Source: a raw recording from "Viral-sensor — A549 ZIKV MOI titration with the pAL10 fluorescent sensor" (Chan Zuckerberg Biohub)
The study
Live A549 human lung adenocarcinoma cells carrying a fluorescent Zika-virus sensor were filmed on a Dragonfly confocal, in an uninfected well and in wells given Zika virus at MOI 0.2, 1 or 5 (16 fields per condition). The collection is a dose titration within a viral-sensor timelapse effort.

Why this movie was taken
It is one field of the MOI 0.2 well (06), the lowest virus dose, not selected for its content. Left: fluorescence, white = pAL10 (GFP readout). Right: label-free phase of the same field, one plane. From general knowledge, not the record: such sensors are anchored in the endoplasmic reticulum and move into the nucleus once cut by the viral protease. 100 frames, 30 min apart, 0 to 49.5 h after the first frame; time since infection is not recorded. 0.412 µm per pixel. Fluorescence is a projection that may not span the cells' depth, shown with gamma 0.7 and fixed contrast; the brightest parts can saturate. No bleaching, drift or focus correction. Fields of one well may overlap.

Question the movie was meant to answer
Does the sensor's distribution or brightness change in individual cells at this dose, and if so when, in how many cells, and with what change in cell appearance?

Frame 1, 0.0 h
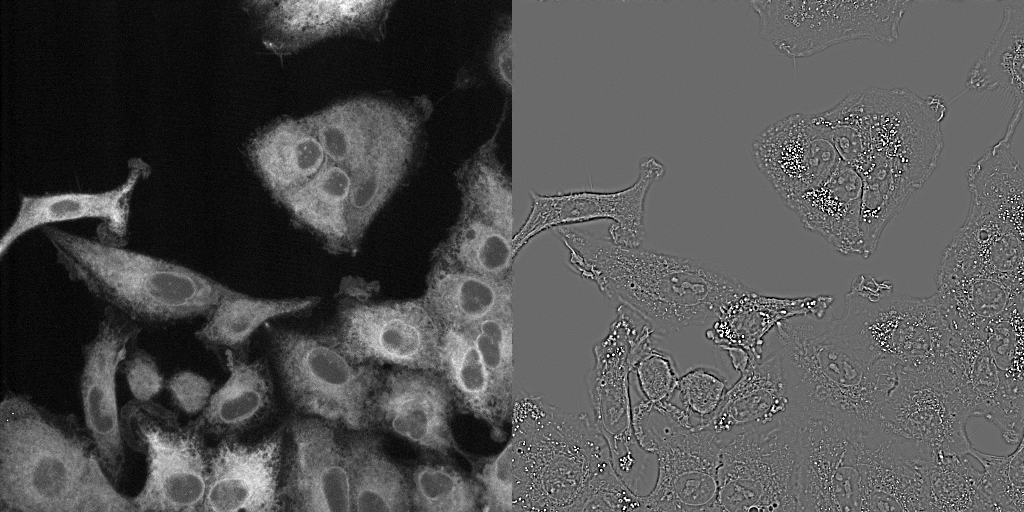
These A549 lung epithelial cells carry pAL10, a sensor that probably works like other reporters of this kind: an anchor holds GFP on the endoplasmic reticulum, and the Zika protease NS2B-NS3, made on that same membrane once the incoming RNA genome is translated, cuts it free to enter the nucleus. The readout is therefore a change in where GFP sits, cell by cell, reporting viral protease activity rather than virus entry. At MOI 0.2, Poisson statistics predict that only about a fifth of cells would receive an infectious particle at first, so later converts could come from spread.

At this moment, most cells look uncut. pAL10 fills a lacy cytoplasmic network and outlines the nuclear envelope, which is continuous with the ER, while nuclei stay darker. The nuclei are not empty; the faint signal inside could be out-of-focus ER light or a little free GFP, and contrast is weaker in a few cells, such as the large one at the lower left. Expression differs between neighbours, so each cell must serve as its own baseline.

The cells are mostly spread and healthy-looking, in islands with open space to grow into, and many hold refractile granules, possibly lipid droplets or other vesicles. Two small round cells may be dividing, newly divided or poorly attached; one frame cannot say.

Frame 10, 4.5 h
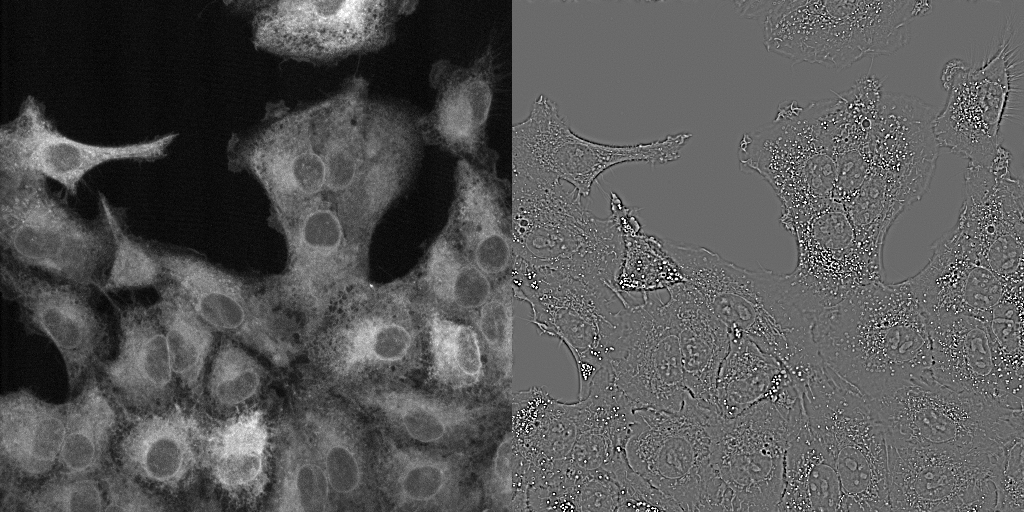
The cells spend these hours dividing, crawling and closing gaps, with no clear sign yet of viral protease activity. pAL10 still marks the ER and nuclear rims around darker nuclei in most cells. That doesn't show they are uninfected: protease must first be translated and accumulate, and in dengue-infected cells a similar ER-anchored reporter began entering nuclei only about 8 h after infection (PMC9640912).

The large cell at the lower left divides. At 0.5 h its nucleus is replaced by a dark, irregular patch, probably condensed chromosomes excluding ER; by 1 h it is a ball on radiating retraction fibres, and by 1.5 to 2 h two bodies lie there, one with a rimmed, dark nucleus. The two small round cells look like newborn daughters: by 1 h they have flattened side by side, and facing nuclei ringed by pAL10 follow, as expected once ER membrane has rebuilt the envelope.

The isolated island puts out a protrusion that meets the main sheet by about 1.5 to 2 h, and a nucleus then moves into the widening bridge, probably by ordinary epithelial migration. A few cells brighten around the nucleus, notably one near the lower edge, perhaps because they become thicker or more compact. The small granule-rich cell repeatedly changes shape, and its nucleus becomes hard to distinguish, so its sensor state is uncertain.

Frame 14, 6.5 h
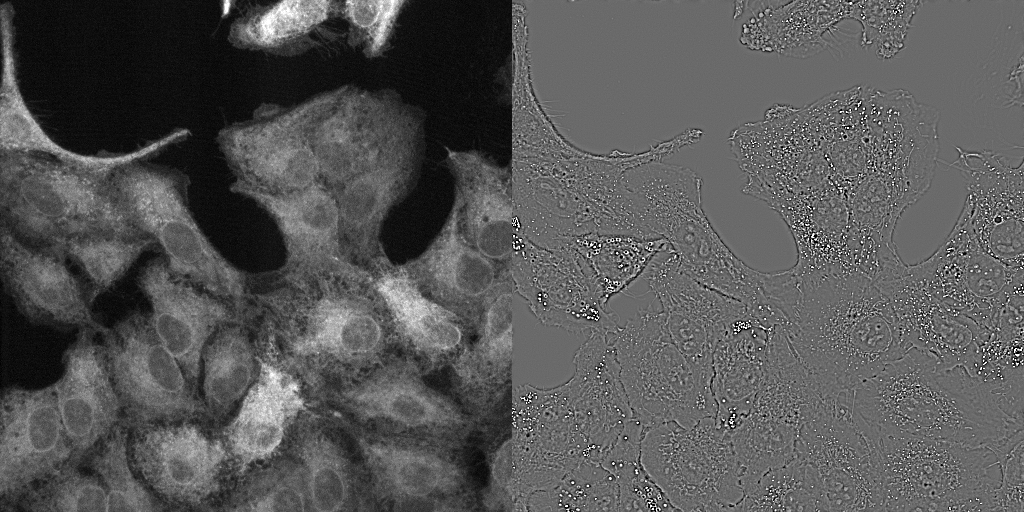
The A549 cells are still in a migratory phase, with no convincing sign of sensor cleavage. At the edge of the open space, one cell pushes out a broad lamellipodium by 5 h, elongates, and reaches its neighbours by about 6 to 6.5 h, its nucleus following. This bridges the inlet and encloses the small granule-rich cell. Such movement probably combines actin-driven protrusion at the front with myosin-driven contraction behind. Bright pAL10 specks gather ahead of its nucleus, but other cells have them too, and their identity is unknown.

The bright cell at the top withdraws around 5.5 to 6 h, leaving fine retraction fibres; two bright bodies with nuclei are there at 6.5 h. That could be division or simply migration, since most of it happened out of view.

Nuclear contrast falls, sharpens at 6 h and falls again in many cells together, which suggests focus shifts rather than protease activity. Both brightest cells elongate but keep darker nuclei at 6 h, so their brightness doesn't indicate conversion.

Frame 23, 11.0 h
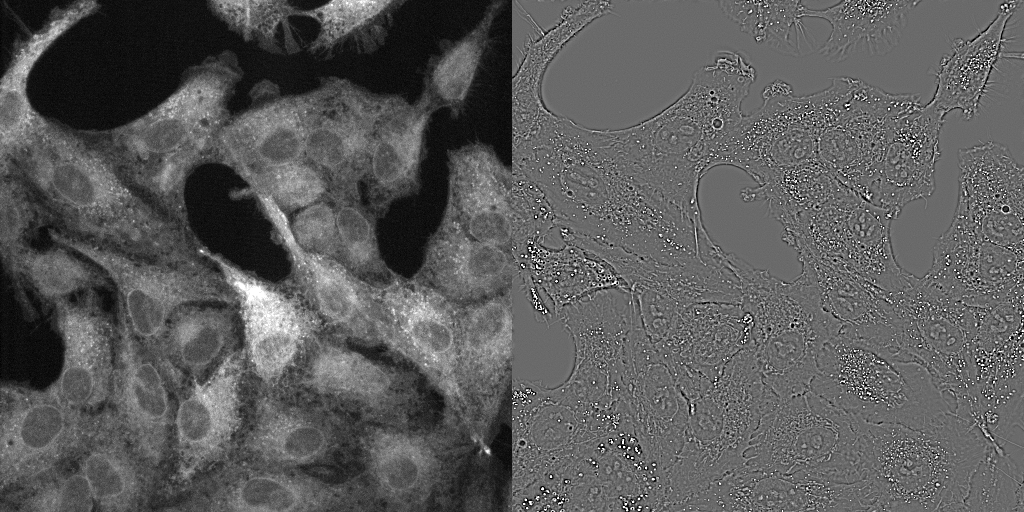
The A549 cells keep rearranging and dividing, with no convincing protease signal: at 7 to 9 h, most nuclei are clearly darker than the surrounding pAL10-labelled ER, including those of both brightest cells. Weaker contrast later, again across many cells, supports the focus explanation.

Two cells of the island pass through mitosis. The first still has an ordinary dark nucleus at 8 h, then rounds at 8.5 h with a chromosome-like dark centre, leaving retraction fibres where its broad edge had been. By 9 h it is two blebbing bodies with ragged lobes, as expected when the cortex contracts during cytokinesis, and both have re-spread by 9.5 h. A second cell is rounded at 10 h with an irregular dark centre, and two compact bodies lie there at 10.5 to 11 h; their poor nuclear contrast needn't mean cleavage.

The neighbouring sheet advances behind a ruffling edge and meets the island by about 10.5 to 11 h, enclosing an oval gap. Two pAL10-bright cells elongate beside it, one extending a thin process. A granule-rich cell in the lower sheet loses its nuclear outline at 11 h, perhaps through rounding or focus, and needs following.

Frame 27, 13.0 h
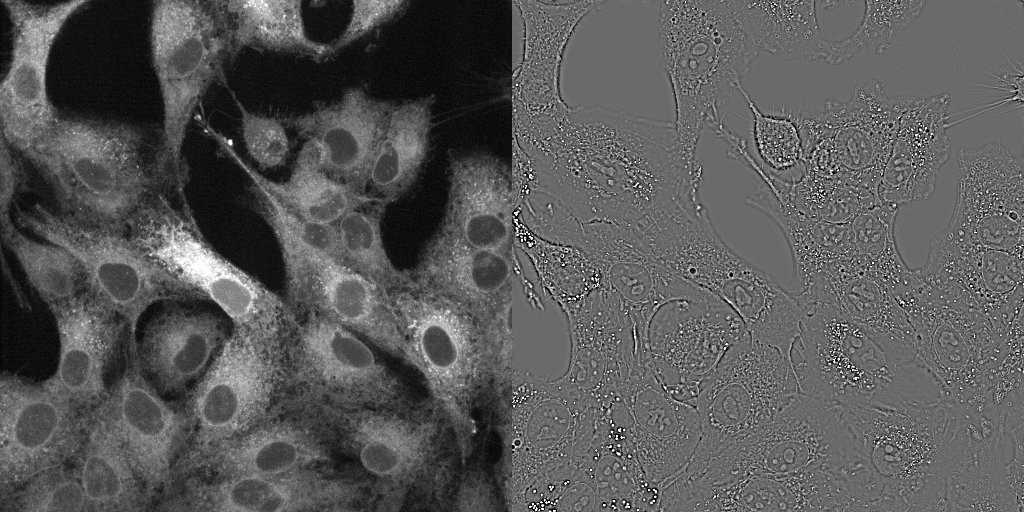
The island loosens from the sheet as one of its cells divides beside the gap. A sheet cell moves into the open space from 11.5 h. The island cell next to it has a normal dark nucleus at 12 h, but at 12.5 h that is replaced by a lacy dark patch, probably condensed chromosomes excluding ER, while its margin pulls in on fine fibres. By 13 h it has become a compact round body held by a thin tether and a smaller body beside it, probably its two daughters, and the oval gap has opened. Mitotic rounding explains the retraction, although weak adhesion to the advancing sheet may have helped.

The brightest cell broadens its process into a fan, its tip a fringe of fine pAL10-labelled strands, probably ER tubules drawn forward along microtubules.

In good focus at 12 and 13 h, most nuclei are dark, so there is no widespread cleavage. The granule-rich cell flagged at 11 h regains a clear dark nucleus, so it had not converted. Small outlined nuclei in the earlier daughters also fit division. The brightest cell's nucleus, however, is paler than its neighbours' at 13 h, as is a nearby one less strongly. Early GFP release is possible, but stray light from abundant ER could do the same, so both need following.

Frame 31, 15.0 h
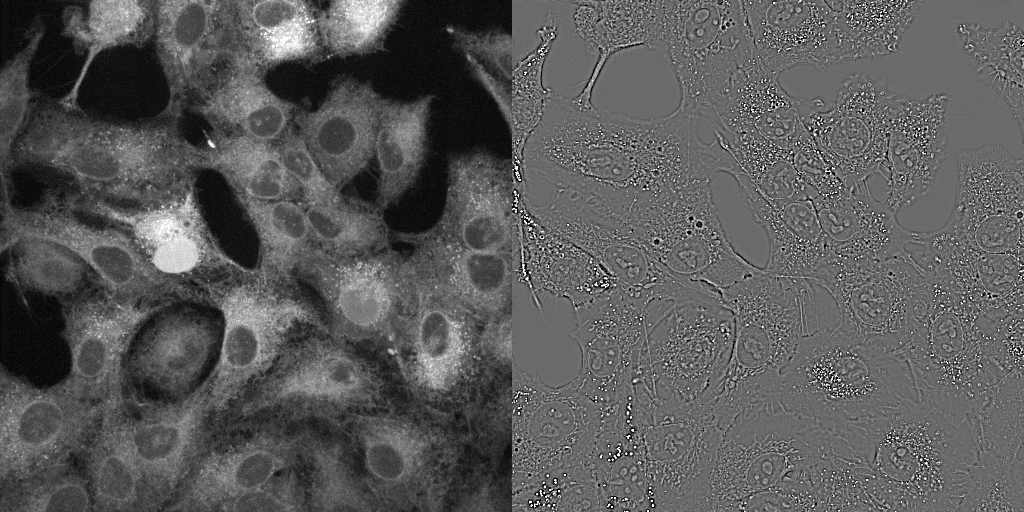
Viral protease is now probably active in the brightest cell: its nucleus goes from paler than its neighbours' to uniformly bright, outshining much of its own cytoplasm by 14.5 to 15 h. Adjacent nuclei stay dark, so neither focus nor stray light explains this well, and the pale nucleus at 13 h was probably early GFP release. Cytoplasmic pAL10 remains strong, so uncut sensor or free GFP probably persists there. This cell also draws in its fan and compacts, with round dark vacuoles beside the nucleus. These could reflect viral ER remodelling, but infection needn't be the cause.

The second pale nucleus flagged at 13 h follows more weakly, standing out from its cytoplasm by 14.5 h, a probable second convert. One very bright cell at the top has no readable nucleus yet.

The island cell that divided re-spreads from 13.5 h, and by 14.5 h both daughters show small, rimmed, dark nuclei, so this mitosis left no GFP trapped inside. A large neighbour's lobe helps close the gap, while a beaded process there shrinks to a remnant.

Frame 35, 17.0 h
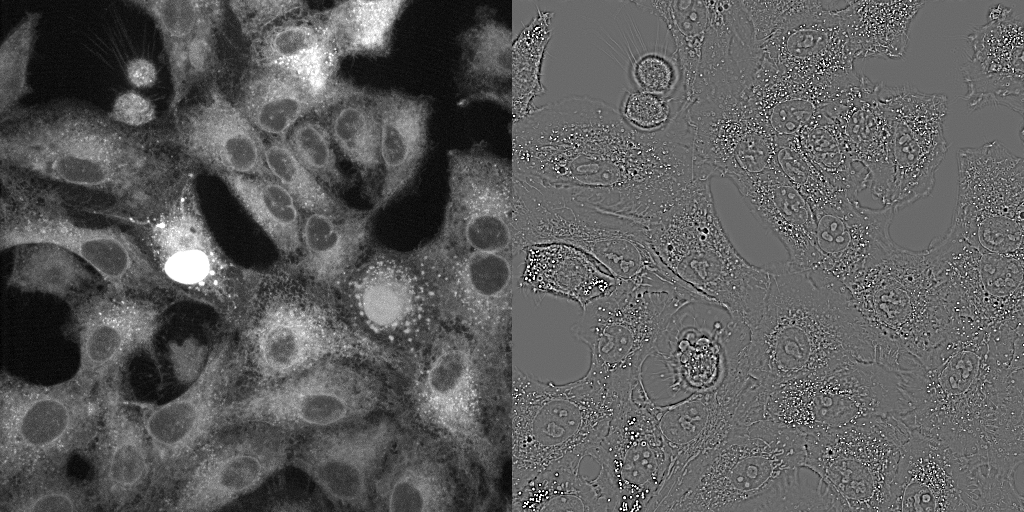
Viral protease activity now looks well established in two cells. In the brightest, GFP keeps accumulating in the nucleus until it saturates the display by about 16 to 16.5 h, so further gain can't be measured. The second cell's nucleus now clearly outshines its cytoplasm, firming up the earlier call. Both gather bright pAL10 bodies around the nucleus by 16.5 to 17 h, perhaps from ER remodelling or from sensor caught in clumps or degradative vesicles. Neither has rounded up, so nuclear GFP precedes any obvious damage.

Nearby, a large cell rounds at 15.5 h, splits by 16 h and re-spreads, with dark, rimmed daughter nuclei by 17 h. In this cell, division did not leave GFP in the nuclei and so did not mimic cleavage. A different pAL10-bright cell, hanging over the upper-left open space by a thin stalk at 15 h, also rounds at 16.5 h and is two balls by 17 h, through division. A third cell contracts at 16.5 h, leaving retraction fibres, and is irregular and blebbed at 17 h: division or death, still undecided.

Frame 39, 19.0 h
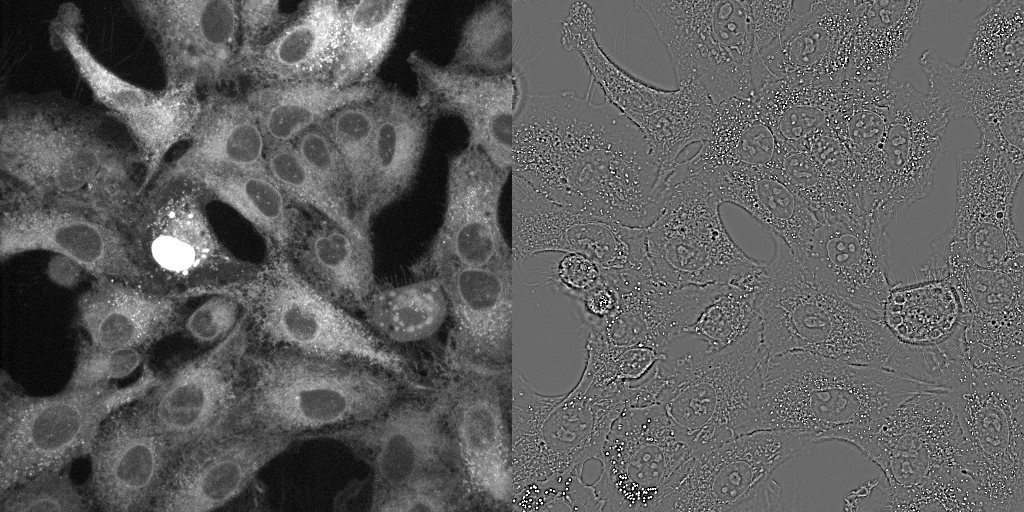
The two cells with active protease now part ways. The brighter keeps its GFP in a display-saturating nucleus and stays attached, without rounding. The second loses its bright nucleus: GFP is concentrated there at 18 h, but by 18.5 h it is dispersed, and by 19 h the cell is a ball on retraction fibres, with pAL10 granules ringing a dark, chromosome-like centre. Breakdown of the nuclear envelope in mitosis probably freed the GFP, although no daughters are visible yet. Loss of nuclear GFP here therefore doesn't mean the protease has stopped. Bubble-like compartments ring its margin from 17.5 h, before it rounds; Zika raises ER-derived vacuoles and a paraptosis-like death in other cells (PMC6971992), so they may be early damage, but there is no lysis.

Elsewhere, no new conversion is clear. The blebbed cell left undecided at 17 h splits by 17.5 h into daughters that show darker nuclei, so it was dividing. The pair of balls at the upper left re-spreads, one extending a long process. A dim cell bordering the lower-left space rounds at 18.5 h, then appears as two unequal bodies: division or fragmentation.

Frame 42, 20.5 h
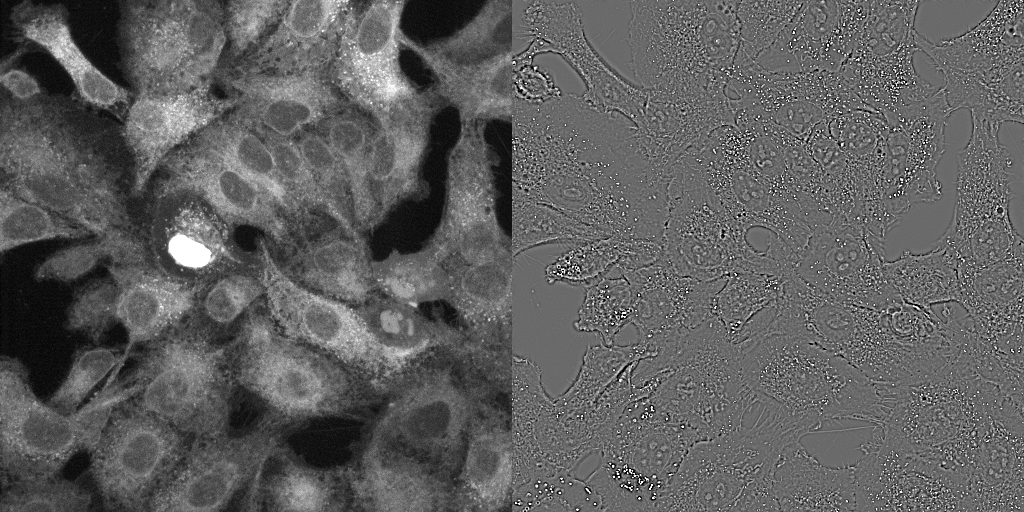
The second convert divides despite its vacuoles. The round cell persists at 19.5 h, becomes two adjoining bodies by 20 h, and both are flattening by 20.5 h. Its marginal bubbles have not led to lysis, and its GFP probably dispersed because the nuclear envelope opened in mitosis. GFP is now gathering again in the daughters, most clearly in the lower one as several bright, separate lobes. Re-import of already cleaved GFP into reforming nuclei would explain this without new protease activity. The lobes could be an incompletely reassembled nucleus or fragments left by faulty chromosome segregation; later shape should tell.

The brightest convert stays attached, its nucleus still saturated, while its large perinuclear bodies become less prominent and the adjacent gap narrows. The dim cell's two unequal bodies flatten, favouring division over fragmentation. No new conversion is clear: nuclei are dark at 20 h, and the weaker contrast at 20.5 h, shared by many cells, probably reflects focus.

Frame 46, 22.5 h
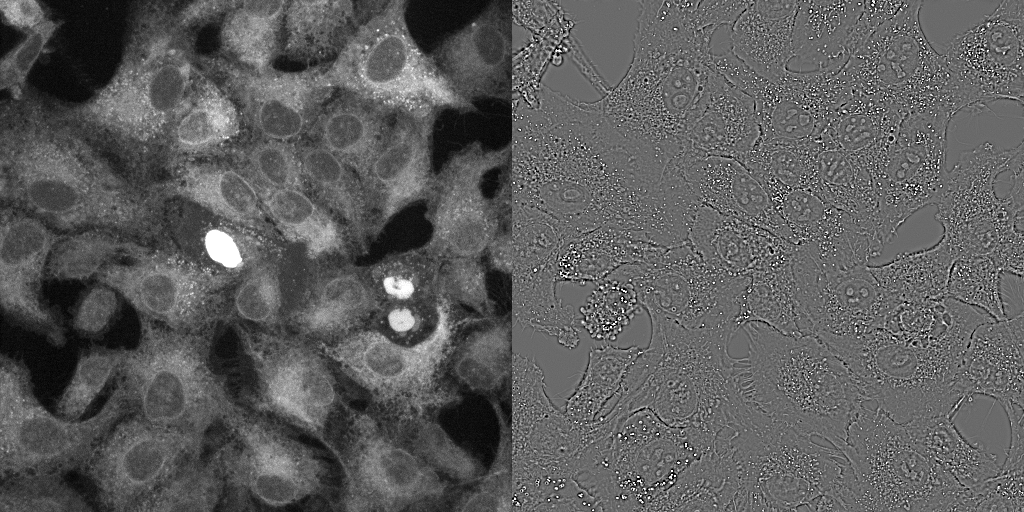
Both daughters of the second convert now rebuild strongly GFP-bright nuclei. The lower one's separate lobes consolidate by 21.5 h into a compact, mostly rounded nucleus, favouring delayed reassembly over lasting fragmentation. Their cytoplasm darkens as nuclear GFP approaches saturation, consistent with re-import, although continuing cleavage may contribute. Infected cells can therefore divide and pass the cleaved reporter to both daughters, so two bright nuclei here don't mean two infections. Bubble-like compartments already crowd the lower daughter's nucleus from 21 h, like those that ringed its mother before division, so this disturbance may have been inherited.

The brightest convert loses most of its granular perinuclear pAL10 by 22.5 h, while its nucleus stays saturated. Cleavage may be outpacing sensor supply, though reduced synthesis or degradation could also deplete it. The adjacent gap closes beneath dim, smooth cytoplasm, probably a spreading lamella.

A cell above stays paler in its nucleus than its neighbours at 22 h, in good focus: a possible third convert. A granule-rich cell by the left opening, apparently one of the dim cell's daughters, rounds into a blebby cluster from 21.5 h. Its nucleus doesn't brighten, so the blebbing needn't involve protease and its outcome is open.

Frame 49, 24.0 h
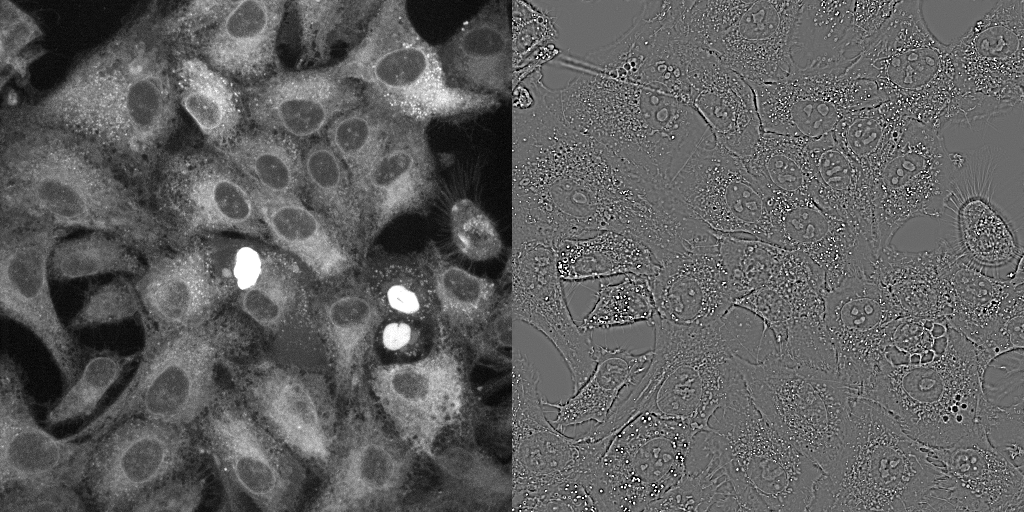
The three GFP-bright nuclei persist, but their cells increasingly show disturbed membranes. The brightest convert's nucleus becomes irregular while still saturated, and its sparse pAL10 specks now lie in a smooth, dim cytoplasm that probably includes the lamella seen earlier. The second convert's daughters keep compact, bright nuclei in dark cytoplasm, and the bubble-like vacuoles beside the lower nucleus are now large and tightly packed. Similar vacuolation occurs in Zika-infected cells elsewhere, but no lysis is visible here. Vacuoles alone are not diagnostic: the neighbour below gains pAL10-excluding vacuoles or droplets at 23.5 h while its nucleus stays dark.

No new conversion is clear. The possible third convert's nucleus is still somewhat pale at 24 h, but remains darker than its bright, compact cytoplasm.

A cell at the right edge rounds abruptly by 24 h, leaving retraction fibres and no clear nucleus, probably for mitosis. The blebby cell by the left opening loses its blebs and re-spreads between 23.5 and 24 h, so its blebbing was reversible and did not lead to death.

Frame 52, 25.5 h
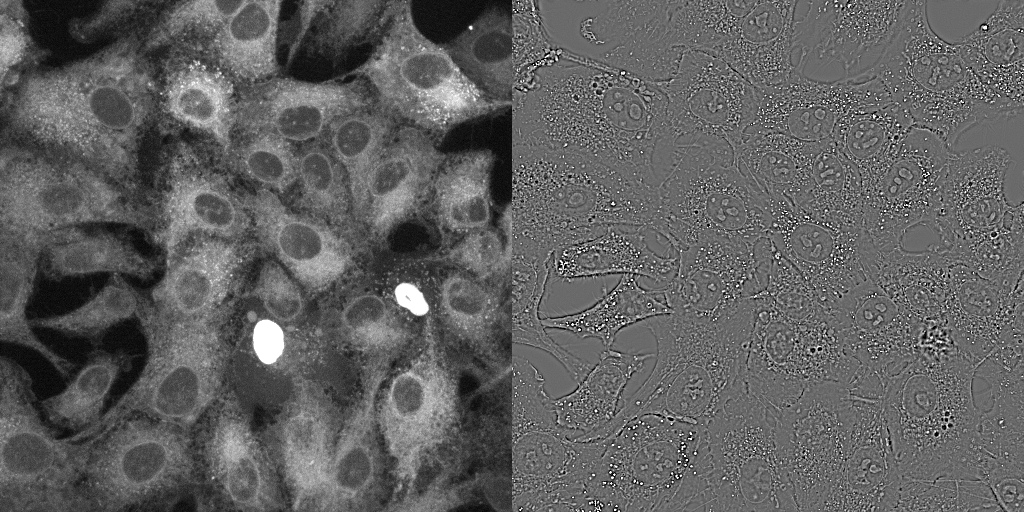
The lower daughter of the second convert dies between 24.5 and 25 h. Its nucleus is still compact and GFP-bright at 24.5 h beside the vacuoles, but by 25 h only faint GFP-containing bodies and a cluster of blebs remain, shrinking to a clump by 25.5 h while neighbours cover the space. Such abrupt GFP loss suggests membrane rupture releasing soluble GFP, and the preceding vacuoles fit the vacuolating death reported for Zika elsewhere. Death comes roughly 10 h after clear nuclear GFP in this lineage; infection is the likely cause, though a faulty division could have contributed. Its sister survives with a bright nucleus.

The brightest convert's nucleus squeezes past a neighbour's at 24.5 h, then regains a smooth oval by 25.5 h. Its earlier irregularity was therefore probably mechanical, not a sign of damage.

The rounded right-edge cell becomes two spreading cells by 24.5 h, the upper with a dark nucleus by 25.5 h, confirming mitosis. The possible third convert remains pale but unresolved.

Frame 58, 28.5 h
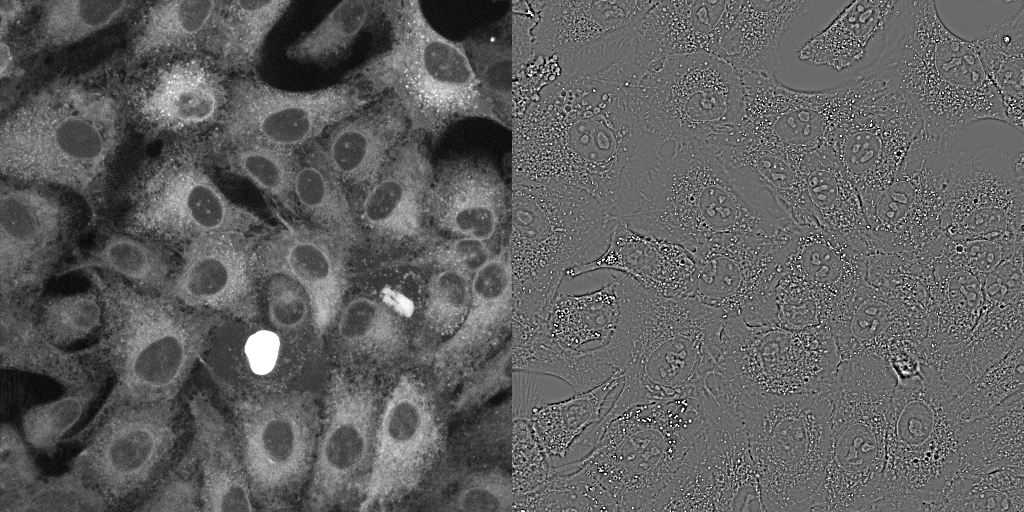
The surviving daughter of the second convert is probably failing now. Its nucleus is still GFP-bright at 26 h, but turns lobed and ragged by 27 to 28 h, and by 28.5 h it has shrunk and dropped below display saturation, with pAL10 specks beside it. Nuclear collapse with GFP leaking out would explain this; compression by neighbours could explain the shape but less easily the loss. Its dead sister's remains shrink to a compact refractile body just below.

The brightest convert, in contrast, keeps a saturated nucleus and stays attached in dark cytoplasm. Granules or small vesicles now crowd around that nucleus, so its outcome lags the other lineage despite similar GFP.

No new conversion is clear: the possible third convert's nucleus remains darker than its bright cytoplasm. The small cell just above the brightest convert has a patchy, pale nucleus, which may be overlap and needs following.

Elsewhere, low lamellae from surrounding cells spread into the left opening by 27 to 28.5 h, while a cell there shortens from a spindle to a compact shape.

